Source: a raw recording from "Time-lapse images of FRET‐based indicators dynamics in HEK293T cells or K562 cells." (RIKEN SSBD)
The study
Clustered protocadherins are cell-surface adhesion proteins involved in neuronal self-recognition. The dataset tests FRET-based indicators of protocadherin binding between cells, comparing original with optimized linkers and matched with mismatched protocadherin pairs.

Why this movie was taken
It is one of several recordings of the matched γB2 pair with optimized linkers. Two separately transfected live human HEK293T populations were mixed and imaged 24 h later: one expresses mouse γB2 with the donor mTurquoise2 in EC1, the other γB2 with the acceptor Venus in EC5; both lack the intracellular domain. Both panels show the same 27.6 x 7.2 µm field at a cell-cell contact: top, cyan, donor (405 nm excitation); bottom, yellow, acceptor excited directly at 515 nm, not a FRET channel. Confocal, 60x, single plane; 60 frames about 1.06 s apart, 0 to 62.4 s. Between frames 10 (9.5 s) and 11 (10.7 s), a 515 nm pulse was aimed at an undrawn 2.8 µm circle, about 26% from left and 46% from top of each panel, to bleach Venus. Lightly smoothed, enlarged 3x (0.046 µm per pixel), fixed contrast per channel, no drift or fading correction; brightest donor pixels saturate.

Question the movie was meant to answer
Does donor or acceptor intensity at the contact change after the bleaching pulse, where, and how does it behave afterwards?

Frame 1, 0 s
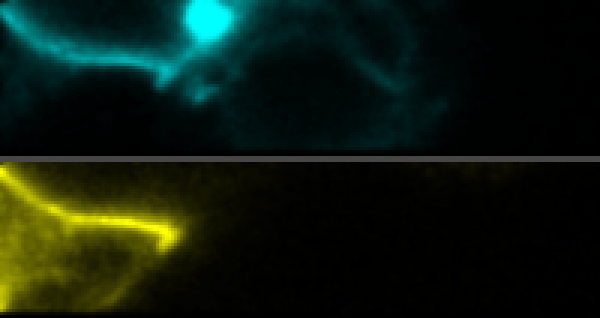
Two HEK293T cells are adhering through γB2 protocadherin, each supplying one half of the bond. From other structural work, clustered protocadherins of the same isoform pair head-to-tail across the gap through EC1-EC4. That arrangement should bring mTurquoise2 in EC1 of one cell close to Venus in EC5 of its partner, so that excited donor passes energy to Venus and dims. Destroying Venus should stop that transfer and brighten the donor, if the pair is truly engaged. Later Venus recovery would report how readily unbleached γB2 moves in. Without the intracellular domain, any retention must come mainly from the extracellular and membrane-spanning parts.

Before the pulse, the contact is already established: donor and Venus trace the same curved junction, ending in a small hook where the cells part and where the bleach is aimed. Each label marks only one cell's membrane, so the junction's brightness over the Venus cell's faint free edge and the dim donor membranes beyond the hook suggests γB2 accumulates there, probably trapped by trans binding. Diffuse Venus inside its cell is probably protein in the secretory pathway; the saturated donor body near the hook may be an intracellular store or a membrane aggregate. Co-localization alone does not demonstrate FRET.

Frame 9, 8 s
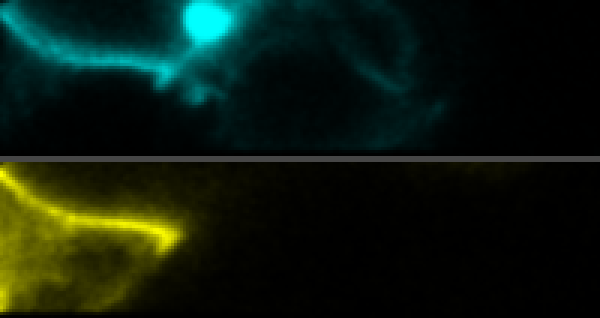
The γB2 junction holds steady through this baseline: donor and Venus keep the same curved line and the same hook, with no lasting change in donor brightness beyond frame-to-frame flicker. Venus at the contact has slipped by only a few percent, too little to separate from imaging bleach. A steady level does not mean the molecules are still, because bound γB2 could be exchanging with free γB2 without altering the total, and only bleaching one patch can reveal that.

The cells themselves are alive and moving a little. The donor cell's thin membrane folds just beyond the hook change shape over seconds, probably through actin-driven ruffling, and the junction as a whole bows very slightly toward the Venus cell, by about 0.1 µm or less. The diffuse Venus inside its cell keeps nearly the same pattern, so its compartments are moving slowly on this timescale. An abrupt donor rise confined to the hook after the pulse would be hard to blame on motion this small.

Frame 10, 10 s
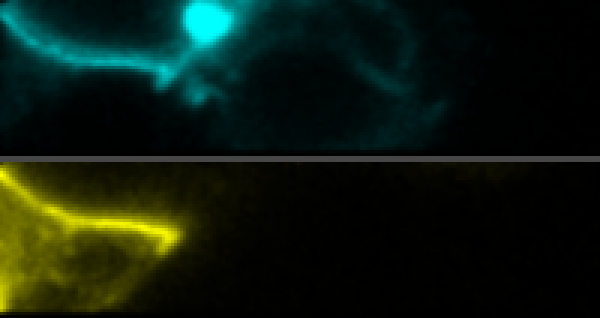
The γB2 junction is still intact and unbleached. Venus at the hook is as bright as before and donor there has not risen, so this is the last baseline state, just before the pulse. Over about ten seconds, neither partner has visibly built up at the contact or left it, as expected if binding and exchange are balanced, or if the molecules are simply held in place. Small shifts in brightness along the Venus line are within its usual flicker.

Inside the Venus cell, the labelled material still surrounds a dark, rounded region about 3 µm long and 2 µm deep, just beneath the contact, much as it has since the start. That region probably is an organelle or vacuole that excludes γB2, with secretory membranes around it. This nearby intracellular Venus matters for what follows: the pulse may bleach some of it too, and its drift could slightly alter the signal beside the hook without any change in adhesion.

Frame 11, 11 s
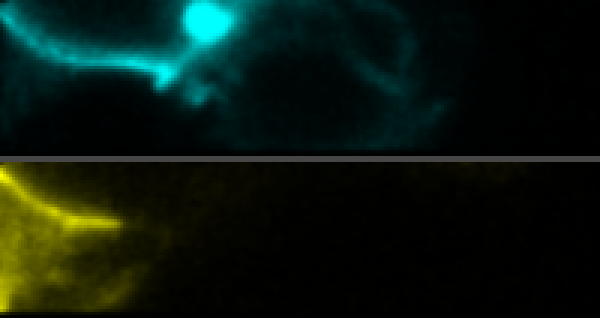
The γB2 bonds at the hook have lost their energy acceptor while the adhesion itself stays in place. The pulse has bleached Venus along the last 2.8 µm or so of the junction, down to about an eighth of its former level at the hook, and some of the Venus inside the cell behind it. The donor still traces the same line and hook, so the membrane has not pulled away.

Over that same stretch mTurquoise2 is now brighter, by roughly 35% at the hook and less toward the bleach edge, while donor membrane farther beyond the contact is unchanged. The rise far exceeds the baseline flicker of a few percent. This is what release from FRET should look like: donor that had been passing energy to Venus across the gap now emits it instead, which suggests the two γB2 molecules were truly bound. Two light effects could imitate it: bleached YFPs can turn into a cyan-emitting form, and some cyan proteins brighten by 10-15% after light at the YFP wavelength [PMC3072413]. The rise here is larger than the second effect, and the donor channel gains several times less per Venus lost inside the cell than at the contact, which weakens the first.

The surviving Venus ends abruptly at the bleach edge, so little γB2 has spread in from the neighbouring junction during the first second.

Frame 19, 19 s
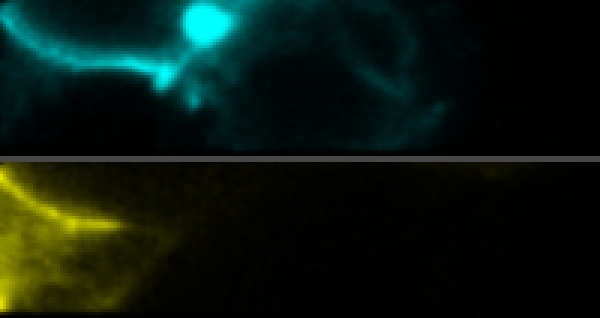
The γB2 at the junction is staying largely where it was, about nine seconds after losing its acceptor. Surviving Venus still ends at the same place and as sharply as just after the pulse, with a faint thread along the bleached stretch toward the hook. A freely diffusing membrane protein would probably have blurred this edge by a micrometre or more, so most γB2 is probably held by its trans bonds, perhaps reinforced by cis contacts between neighbours. At the contact only about 3% of the lost Venus has come back. The bleached Venus inside the cell behind the hook has regained only a little more, roughly a tenth of its loss, so that compartment is not a fast supply either.

Donor at the hook stays bright throughout, now about 40% above its baseline, and FRET has not visibly returned, as expected with so little fresh Venus arriving. Donor along the rest of the bleached stretch also holds its raised level.

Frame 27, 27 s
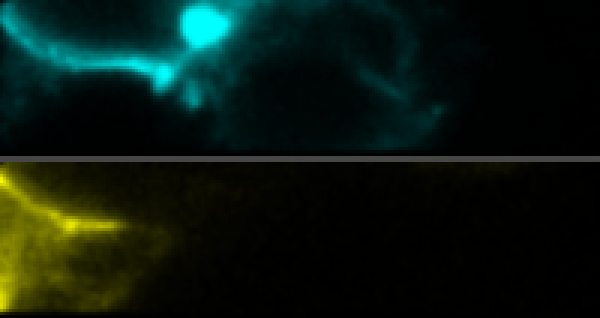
The bleached γB2 is still not being replaced: some 16 seconds after the pulse, surviving Venus along the junction ends at the same place, fading out over less than a micrometre, and the stretch toward the hook holds only faint signal. Bleaching destroys the fluorophore but probably not the adhesive domains, so dark γB2 presumably still occupies its bonds and leaves few vacancies for fluorescent molecules. This lack of advance strengthens the case for a slowly exchanging lattice, though the contact could also be short of free γB2 to supply it.

mTurquoise2 at the hook remains bright, as expected if its partners still carry dead acceptors. The steady donor shows that FRET has not resumed, but it cannot reveal whether donor molecules themselves exchange, since they were never bleached.

Intracellular Venus shifts slowly and remains faint behind the hook, with no visible delivery to the bleached junction. Along most of the unbleached junction Venus has faded by roughly 15-20% since the start, more than flicker and most simply imaging bleach, while the bend in the contact has kept its level.

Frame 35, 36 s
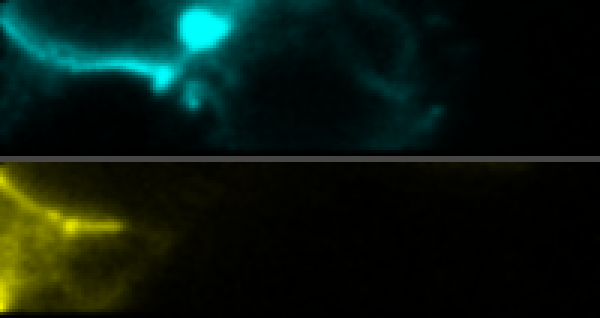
The γB2 junction keeps its molecules in place about 25 s after the pulse. Surviving Venus still ends at the same point, and the bleached stretch toward the hook has not refilled. Free membrane proteins often diffuse at around 0.1 µm²/s, which over this time would spread label by roughly 3 µm, about the length of the bleached stretch. The persistent edge therefore implies much slower movement, probably because bound γB2 must first let go before it can move. mTurquoise2 at the hook stays bright, so energy transfer has not visibly returned. Donor along the neighbouring stretch of contact has edged up rather than down, while Venus there has slowly faded. Gradual loss of acceptors to imaging light would do this by releasing more donors from FRET, although a small focus change could contribute.

The donor cell's unattached membrane is not frozen. Just beyond the hook, its thin folds curl into a small arch over these seconds, probably driven by actin, and they are now over 40% brighter than at the start, a steady gain that began before the pulse and so probably reflects membrane gathering there rather than FRET. The donor cell is lively, although fold movement does not itself measure how fast γB2 diffuses there.

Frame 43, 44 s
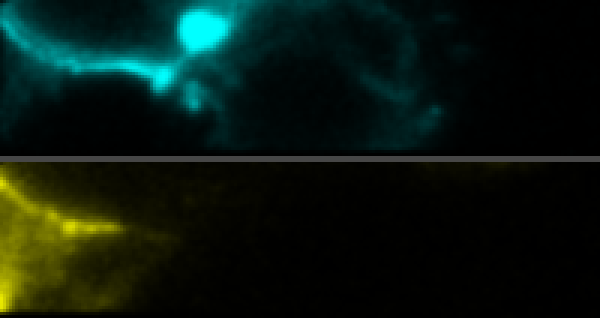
The γB2 junction shows no detectable exchange about 34 s after the pulse, so whatever turnover occurs there is slow even on this longer timescale. Surviving Venus still stops at the same bleach edge. A faint thread continues toward the hook, but it has not clearly built up since it was first seen, so it is probably incompletely bleached γB2 or a small mobile fraction rather than a growing supply. mTurquoise2 along the bleached stretch and hook stays bright, consistent with donors still lacking working acceptors, although a few hook pixels close to saturation could hide a small decline.

Inside the Venus cell, the dark rounded region keeps its rim of label, dimmer than at the start, while Venus deeper in that cell has slowly brightened, probably as secretory membranes shift or move into the focal plane. None of this material visibly reaches the bleached junction. The donor cell's small arch beyond the hook has become more compact while continuing to brighten, so membrane is probably still gathering there.

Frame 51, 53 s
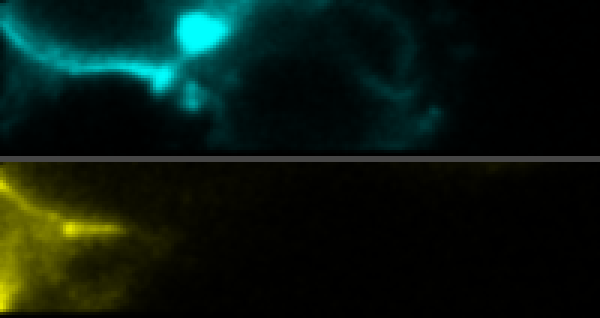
The γB2 junction still shows no measurable turnover about 43 s after the pulse. Surviving Venus ends at the same bleach edge, and the faint thread toward the hook has not strengthened, which argues against a mobile pool steadily feeding the bleached stretch. mTurquoise2 still marks the whole line and hook and has not weakened: the hook remains roughly 45% above its baseline. Renewed FRET would have pulled it down.

The contact is fixed in composition but not in space. Since the start it has bowed into the Venus cell by about 0.3-0.4 µm, donor and Venus lines moving together while the interior of the Venus cell stays put, probably because the donor cell is pushing forward. The two membranes travel as one, as expected of a firm adhesion. Inside the Venus cell the dark rounded region and its rim persist within a few micrometres of the junction, yet Venus does not visibly refill the bleached membrane.

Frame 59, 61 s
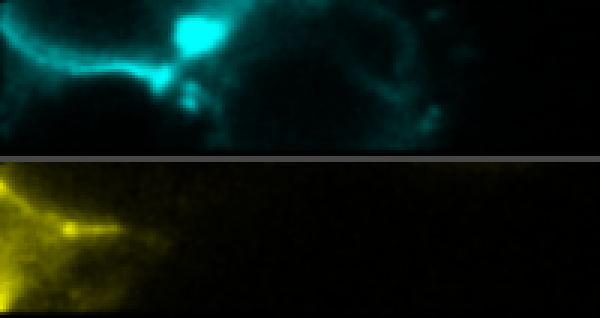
The γB2 junction reaches the end of the recording without visible exchange, about 50 s after the pulse. Surviving Venus still stops at the bleach edge, and only the same faint thread continues toward the hook. The edge is as sharp as it was just after the pulse, which implies effective movement below roughly 0.001 µm²/s, as expected if trans bonds, perhaps with cis contacts, hold γB2 in place without its intracellular domain. In the related γB4, removing that domain lets the protein form an ordered zigzag array between cells [PMC11830823], so a similar lattice is plausible here.

mTurquoise2 remains bright at the hook, over 40% above baseline. The local donor rise, sustained while Venus stays absent, fits lasting dequenching of bound pairs, though a mismatched pair would be needed to show that it depends on specific recognition.

The donor cell's folds beyond the contact still shift and are now nearly 70% brighter than at the start. The junction itself has bowed about 0.35-0.55 µm into the Venus cell, so what stays still is the arrangement of γB2 within the adhesion, not the adhesion's position.

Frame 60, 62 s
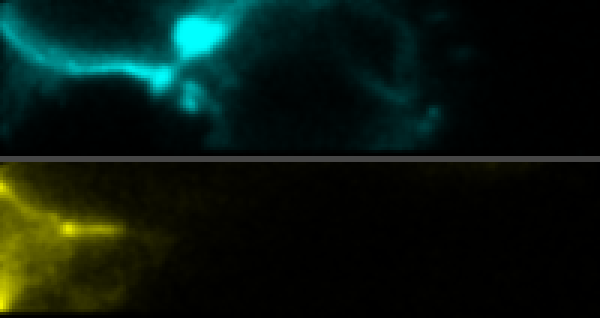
The γB2 junction does not visibly change in this last second, and the recording ends about 52 s after the pulse with the bleached stretch still essentially without Venus. Surviving Venus stops at the same edge, and mTurquoise2 still marks the whole line and remains bright at the hook. Small differences along the donor line and in the haze inside the Venus cell are no larger than flicker.

Across the whole movie, losing the acceptor was followed at once by a local donor rise of roughly 35% that was sustained to the end, with no visible Venus refilling. The simplest reading is that γB2 from the two cells was bound closely enough for FRET, and that the acceptor-bearing molecules then stayed in place. The few hook pixels near saturation make this rise a slight underestimate, and donor mobility was never tested. A scarce supply of free γB2-Venus could also contribute to the lack of recovery, but it would not by itself keep the edge of the bright neighbouring stretch so sharp.

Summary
Two HEK293T cells adhere through γB2 protocadherin: one supplies γB2 with mTurquoise2 in EC1, the other γB2 with Venus in EC5. From structural work, matched γB2 pairs head-to-tail [PMC5106212], which should bring donor and acceptor close enough for energy transfer. From 0 to about 10 s, both labels traced the same stable junction, ending in a hook where the cells part. By 11 s the pulse had bleached Venus along the last 2.8 µm or so of contact, and mTurquoise2 had brightened there, by roughly 35% at the hook, as expected if donors lost their acceptors. Through 62 s the hook donor stayed bright, and Venus ended at the same edge, no more blurred than just after the pulse, with only a faint thread beyond it. Meanwhile the junction bowed 0.35-0.55 µm into the Venus cell with both labels moving together, and the donor cell's folds beyond the hook brightened steadily by nearly 70%, a trend that began before the pulse. Bound γB2 therefore probably exchanges very slowly, held by trans bonds and perhaps cis contacts. A scarce supply of free γB2-Venus could contribute, but would not alone keep the edge sharp.

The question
Yes, both change. At 11 s, compared with 0 and 10 s, Venus falls to about an eighth of its level at the hook, while donor rises over the bleached stretch, by roughly 35% at the hook and less toward the bleach edge, and not in membrane farther beyond it. At 27, 53 and 62 s, only about 3% of the lost contact Venus has returned, and donor at the hook remains over 40% above baseline. The movie answers direction, place and persistence clearly; the size is a slight underestimate, because a few hook pixels come close to saturation. It supports FRET between bound γB2 molecules, but alone it does not prove it. Conversion of bleached Venus is unlikely, since intracellular Venus bleached with little donor-channel gain, and light-induced brightening of cyan proteins, reported at 10-15% [PMC3072413], is too small to explain it all. One recording with the original linkers rose less, about 16%, as expected for a real FRET signal. Specificity needs a mismatched pair.

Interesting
1. Venus γB2 keeps a sharp bleach edge for about 52 s without its intracellular domain, implying movement below roughly 0.001 µm²/s. Extracellular bonds may suffice to hold it; γB4 lacking this domain forms ordered zigzag arrays between cells [PMC11830823]. I am confident of the retention, less of its cause. Test: repeat the bleach on free membrane, with mismatched pairs and with cis-interface mutants, for several minutes.

2. The large donor body moves roughly 0.7 µm toward the hook between 0 and 62 s, further than the nearby junction shifts (about 0.35 µm). It could be a γB2 store being transported or a membrane fold carried by cell movement. I am confident of the movement, but not of its identity. Test: z-stacks with endosome, lysosome and plasma-membrane markers, with and without actin or microtubule inhibitors.

3. Unbleached Venus fades unevenly: by 53 to 62 s the junction on both sides of the bend has lost about a quarter to a third, while a spot at the bend keeps its level. γB2 may form denser or better-supplied patches, but tilt or focus could explain this; confidence is low. Donor beside the bleached stretch also creeps up by about 15% as Venus there fades, perhaps slow release from FRET. Test: volumetric or super-resolution imaging with unbleached controls.

